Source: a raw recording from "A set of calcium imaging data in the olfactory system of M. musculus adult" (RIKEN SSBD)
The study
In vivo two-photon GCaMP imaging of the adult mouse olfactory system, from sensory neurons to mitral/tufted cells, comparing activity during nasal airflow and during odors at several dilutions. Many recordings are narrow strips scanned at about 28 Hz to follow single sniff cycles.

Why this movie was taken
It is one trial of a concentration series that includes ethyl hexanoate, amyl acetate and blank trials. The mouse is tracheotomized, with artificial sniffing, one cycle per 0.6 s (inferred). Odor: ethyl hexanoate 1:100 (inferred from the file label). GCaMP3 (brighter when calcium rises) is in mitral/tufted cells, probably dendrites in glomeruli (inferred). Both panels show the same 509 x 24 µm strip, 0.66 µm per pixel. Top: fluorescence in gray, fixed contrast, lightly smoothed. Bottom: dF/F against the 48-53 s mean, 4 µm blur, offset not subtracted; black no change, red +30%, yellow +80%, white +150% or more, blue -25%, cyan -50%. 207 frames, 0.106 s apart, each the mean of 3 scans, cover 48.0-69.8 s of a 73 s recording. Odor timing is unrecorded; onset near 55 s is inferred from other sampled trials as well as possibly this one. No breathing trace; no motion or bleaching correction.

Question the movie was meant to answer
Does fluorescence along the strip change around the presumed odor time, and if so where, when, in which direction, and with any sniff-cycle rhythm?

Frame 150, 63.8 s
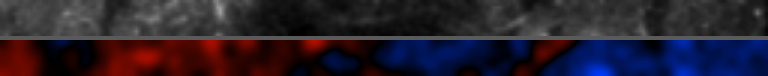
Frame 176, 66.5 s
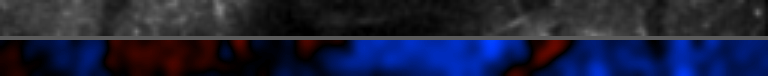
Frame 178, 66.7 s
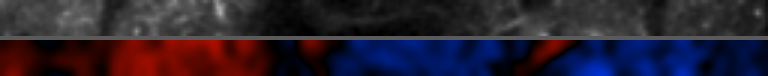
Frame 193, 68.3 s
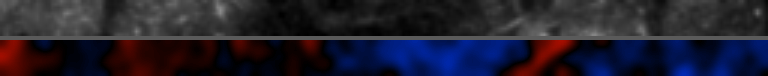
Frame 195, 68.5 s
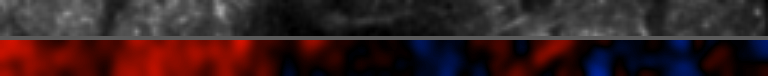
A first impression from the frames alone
The excited glomerulus falls below rest and stays almost unresponsive to airflow for more than 7 s. Seen: after reaching baseline at about 62.4 s, the patch settles about 10-12% down and barely pulses, although its neighbours follow each clean-air sniff. It is still about 3% down at the end. Per the notes, the undershoot recurs at 1:300 and 1:2700 but not in the blank. Inference: low signal plus lost pulse resembles the state of the suppressed patches during the odor, so the undershoot may be missing airflow drive and need not be afterhyperpolarization. Sensory neurons using shared transduction for odor and pressure could be cross-adapted. Persistent inhibition is an alternative.

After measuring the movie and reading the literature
An odor-driven glomerulus goes quiet after the odor
After an odor that strongly excites one glomerulus (a cluster of nerve endings and dendrites for one odor receptor) ends, its calcium signal drops below its earlier resting level and its response to each puff of clean air averages only a third to a half of normal for about 7 seconds, and a second glomerulus did the same when another odor drove it, although a third strongly driven patch did not.

In this tracheotomized mouse, clean air drawn through the nose every 0.6 s makes each patch of mitral/tufted dendrites pulse. Ethyl hexanoate 1:100 roughly doubles fluorescence in one glomerulus and silences some neighbours. The first reader noticed that when the odor ends, the excited glomerulus falls below its starting level and hardly follows the air. The cause cannot be tested here: there is no axon imaging, voltage recording or airflow trace.

The pixels bear the observation out. From 62.4 s the patch drops to about -14%, is still at -8% over the last 2.8 s, and its peak-to-trough pulse shrinks from 9.8 to 3.3% (ratio 0.33, interval 0.21-0.47). All 5 two-cycle fits are below all 30 controls; across the three dilutions 11 of 15 are. 'Neighbours' needs care: left patches pulse nearly normally, but the adjoining right patch and the middle patch are also weak.

The result repeats at 1:300 and 1:2700 and is absent from this patch in the blank. In amyl acetate this patch is suppressed and recovers, while a different glomerulus is driven and then undershoots to -24% with 17% of its pulse. A place-bound artefact is thus excluded, and level and pulse return by the next opened trial. Averaging and blur act equally before and after; slow drift may add about 3% to the dip.

It is not universal. Of five strongly driven patch-trials four show it; a third patch, at the far left, was driven to +50% by amyl acetate and kept baseline and pulse. Three of four moderately driven patches dip yet keep their pulse, and the oblique dendrites lose pulse without an early dip. The blank itself evokes two responses, so it is not a pure null.

Does the low state mean missing airflow drive? In the driven patch its depth resembles suppression by amyl acetate, and at matched dips it keeps less pulse than other patches, in few bins. But the amyl acetate glomerulus goes deeper than its own suppressed level, and the map likeness mostly vanishes in the interior once brightness and excitation are removed. The likeness does not point to sensory neurons either, since suppressed patches were never excited. Bulbar inhibition or intrinsic adaptation (about 55%) and sensory adaptation (about 35%) remain open.

Post-odor inversion is known: PMC13066794 reports lasting suppression of odor-driven glomeruli after offset, and PMC8474650 and PMC4585128 differ on where adaptation arises. What I did not find in print is the fall in the clean-air pulse, but the dataset's own paper was unavailable and may show it. One mouse, single trials: a sound observation, a modest extension, an undecided mechanism.

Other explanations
1) Sensory-neuron cross-adaptation of odor and airflow transduction (about 35%). For: confined to the driven glomerulus, lasts seconds, mean and pulse both fall. Against: no axon data; one driven patch escaped; PMC8474650 found sensory input fell less than bulb output with repeated odor. PMC4585128 argues for reduced peripheral input after 30 s exposure, so print is divided.
2) Persistent synaptic inhibition, or mitral/tufted afterhyperpolarization or spike adaptation (about 55% together). For: depth similar to odor-time suppression; PMC13066794 prefers circuit and intrinsic causes for a like effect. Against: no voltage recording; these cannot be separated here.
3) Calcium extrusion undershoot or indicator non-linearity (under 10%). Against: pulse is lost more than F, and patches at matched dips keep more pulse, in few bins. For: moderately driven patches dip while keeping their pulse, so some of a dip may have no link to drive.
4) Bleaching, drift, focus or detector droop (about 3%). Against: level and pulse are back in the next opened trial, other patches rise, shifts are small. Axial shift cannot be excluded fully; about 1 um of y drift occurs late on the right side in the amyl acetate trial.
5) Residual odor suppressing the patch (about 5%). Against: left patches are already released and overshooting. It could explain slow recovery in R.

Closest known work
PMC13066794 (opened in passages), the nearest: mouse mitral/tufted glomerular two-photon imaging. Post-odor activity is an inverted, anticorrelated image of the odor response, with odor-driven glomeruli suppressed after offset for several seconds and longer with repeats. Same: undershoot in driven glomeruli and rebound in suppressed ones. What is left as new: the fall of the pulse to each clean-air sniff under controlled airflow in a tracheotomized mouse, which the passages I read do not measure.

PMC8474650 (opened): repeated odor lowers mitral/tufted output more than sensory input; most glomeruli returned to baseline after odor, a few had complex off responses. Differs: adaptation is tested with odor pulses, not with air.

PMC4585128 (opened in part): after 30 s of odor, responses to the same and similar odors are reduced, attributed to the periphery. Differs: odor tests, longer exposure.

PMC3610170 (opened in part): sniff-locked mitral/tufted responses; no undershoot text found with my search words.

PMC3578271 (opened in part): off and inhibited responses in juxtaglomerular cells.

PMC3761593, odor afterimage (not available; title seen in a reference list): probably an earlier related report.

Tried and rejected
Bleaching: level and pulse are back by the next opened trial. Lateral drift: small in the ethyl hexanoate trials. Place-specific artefact: rejected by the odor swap. Full loss of pulse: rejected, 33-54% remains for ethyl hexanoate. 'Neighbours all follow clean air': rejected, R and the middle patch are also weak in this trial. 'Every strongly driven patch does this': rejected by the far-left patch in amyl acetate. 'The undershoot map equals the suppressed map': largely brightness and borders, interior partial r 0.09-0.28. Blank as a clean null: it is not, since two other patches respond at 55 s with +30% and +19% and then dip -9 to -10%; contamination, a flow change or a label error could explain that. Concentration dependence: not testable, since excitation is near equal (90-101%) at all three dilutions. One call failed on a library argument and was rerun (then 15).

